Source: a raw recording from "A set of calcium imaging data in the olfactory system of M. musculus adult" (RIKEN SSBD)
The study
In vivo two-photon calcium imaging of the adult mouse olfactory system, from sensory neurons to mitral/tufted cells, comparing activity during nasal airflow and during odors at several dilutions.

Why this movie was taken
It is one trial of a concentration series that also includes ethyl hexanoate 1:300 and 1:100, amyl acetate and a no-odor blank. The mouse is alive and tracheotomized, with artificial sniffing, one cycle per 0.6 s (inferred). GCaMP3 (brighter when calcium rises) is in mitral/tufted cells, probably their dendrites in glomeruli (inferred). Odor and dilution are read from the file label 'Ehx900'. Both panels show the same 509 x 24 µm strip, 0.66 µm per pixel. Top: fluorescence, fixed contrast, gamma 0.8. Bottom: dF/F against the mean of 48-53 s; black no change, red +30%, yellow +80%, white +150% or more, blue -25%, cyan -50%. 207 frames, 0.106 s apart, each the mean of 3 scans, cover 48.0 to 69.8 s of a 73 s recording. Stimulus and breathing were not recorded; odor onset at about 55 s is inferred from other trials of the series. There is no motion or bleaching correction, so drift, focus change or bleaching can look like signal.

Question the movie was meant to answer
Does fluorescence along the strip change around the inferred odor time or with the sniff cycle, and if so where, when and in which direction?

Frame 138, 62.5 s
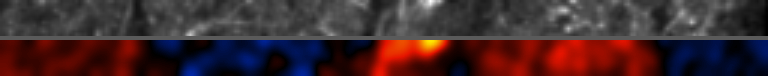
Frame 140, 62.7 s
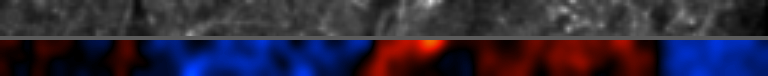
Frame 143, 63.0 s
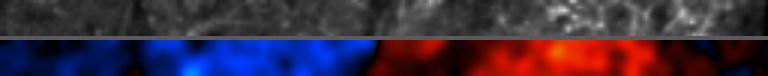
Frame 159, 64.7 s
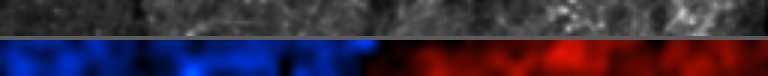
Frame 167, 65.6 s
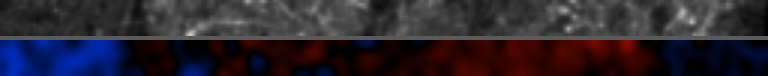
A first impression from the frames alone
The patch loses mean calcium and sniff rhythm after the odor response, then recovers abruptly. Seen: the patch stays near or modestly below baseline during the odor, then falls to about 16-21% below as the two odor-linked responses collapse. Its sniff swing shrinks to about a sixth for nearly three cycles. Between 65.1 and 65.5 s it goes from 13% below to about 6% above baseline in one sniff. A failure timed to the end of the response, with sharp borders and a stepwise return, does not look like indicator decay or bleaching. Inference: the odor may have weakly driven this glomerulus and masked adapted airflow responses, so its removal exposes the loss; alternatively inhibition outlasts the odor and inhalation breaks through at a threshold.

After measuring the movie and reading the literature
Olfactory bulb patch stops pulsing after odor
In 2 of 3 ethyl hexanoate trials in one mouse, and in neither control trial, a patch of the olfactory bulb that normally pulses with every artificial sniff dimmed and almost stopped pulsing for about 2 seconds after the odor, then regained its rhythm over several sniffs.

The cause is untested: no input imaging, drug or odor trace exists, and there is one mouse with one trial per condition.

What is seen: a broad patch (x 150-365), probably one large glomerulus or two adjoining ones, pulses with every artificial sniff at about 23% swing. After the odor its mean falls and its rhythm nearly vanishes in 2 of 3 ethyl hexanoate trials, and in neither of two controls. At 1:900 two cycles swing 5 and 3%; at 1:300 five cycles stay under 8%. Both half-splits of the rows give the same residual swing. Meanwhile R2 pulses fully, R1 brightens and P shifts at most 0.25 px. Averaging and cropping are identical in all trials and cannot create it. Structure correlation in the patch does fall, as dimming dendrites would cause, so a local focus change is unlikely but not strictly excluded. Depth is uncertain (-19 to -36% by offset), but the drop is 1.4-1.6 times the sniff swing whatever the offset.

Two parts of the description fail. Recovery is graded, with sniff peaks climbing -27, -10, +10, +18, +31%, not a step. And the rhythm is already about halved during the odor.

The patch is driven by this odor: cycle mean +76% at 1:100. At 1:900 its mean stays near zero during odor, yet its phase lags up to 96 degrees, so the reader's hidden weak drive is plausible. Patch A shows the same loss in 2 of 3 trials. Failing drive from adapted receptor neurons fits, and elsewhere MT suppression often accompanies reduced glutamate (PMC8059884).

But checks went against a general rule. S, driven to +226%, never goes silent in three trials (a weak test, since it barely pulses at baseline). R1 driven by amyl acetate keeps its rhythm, and A at 1:100 does not drop. Dose order also breaks: 1.7 s at 1:900, 2.5 s at 1:300, no deep drop at 1:100, although slow excitation could mask it. Lingering inhibition is therefore nearly as likely (40% against 45%). R1 rises during the pause, but R1 alone is not sufficient, because amyl acetate drives it harder without silencing the patch.

The inferred source paper (Iwata 2017) was not opened; the file label suggests its Figure 6 and S6 use this series. Suppression after or during odor is known in kind. What remains is a post-odor loss of airflow rhythm with graded return, in 2 of 3 trials, for which I found no report in what I could read. Sensory-axon imaging in the same patch would decide.

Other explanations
1. Circuit inhibition outlasting the odor (about 40%). For: R1 brightens during the pause in both 1:900 and 1:300; P falls although its own mean response at 1:900 was near zero. Against: amyl acetate drives R1 above +100% without silencing P, and R1 is raised at 1:100 without P dropping. So R1 alone does not do it; other or intraglomerular inhibition is open.
2. Residual odor acting as receptor antagonist (about 7%). For: longer at 1:300 than 1:900. Against: the odor excites P at 1:100.
3. Local focus change, motion, spill-over or display effect (about 5%). For: structure correlation falls in P. Against: shifts at most 0.25 px, whole patch affected with a sharp right border, R2 intact, repeat at 1:300. Averaging 3 scans into 0.106 s is identical in all trials and the same averaging shows the 23% swing before, so it cannot make the loss. The 69.8 s cut hides only later events.
4. Change in artificial sniffing (under 2%). Against: R1 and R2 keep pulsing.
5. Threshold breakthrough: not supported; recovery is graded.

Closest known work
NEAREST: PMC8059884 (passages opened): glutamate and MT calcium in the same glomeruli; suppressive MT responses are sparse and often come with reduced glutamate, possibly through adaptation of sensory input. Same: suppression below baseline in MT dendrites. Differs: in the passages read suppression is scored from odor onset to 500 ms after offset; no post-odor loss of airflow rhythm. What is left as new: a transient, odor-specific loss of airflow rhythm with a graded return, in 2 of 3 trials of one mouse.
PMC4585128 (passages opened): 30 s odor reduces later MT glomerular odor responses for minutes, attributed to the periphery. Differs: odor pulses, not airflow, much slower.
PMC13116878 (passages opened): basal glomerular activity depends on nasal airflow; summarizes airflow responses in about 50% of sensory-axon and 80% of MT glomeruli. Differs: no post-odor loss in the passages read.
PMC4219419 (passages opened): off-responses in mitral cells, none in almost 1000 tufted cell-odor pairs; no airflow rhythm in the passages read.
PMC6597857 (passages opened): inhalation-linked suppression visible only with high baseline activity; no post-odor pause in the passages read.
PMC7335155, PMC5890244, PMC3610170 (passages opened): no matching result in the passages read.

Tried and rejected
Stepwise recovery: rejected. 'Every strongly odor-driven patch goes silent afterwards': rejected by S, by R1 in amyl acetate and by A at 1:100. Simple dose dependence: rejected, 1:100 breaks the order. R1 as sole inhibitor: weakened by amyl acetate and 1:100. Motion, repeated frames, global dimming: rejected. Single indicator decay: tau differs, 0.35 and 1.3 s. Absolute percentages: not reliable because of offset. Baseline brightness differs between files in nearly all regions, so it was not compared across trials.

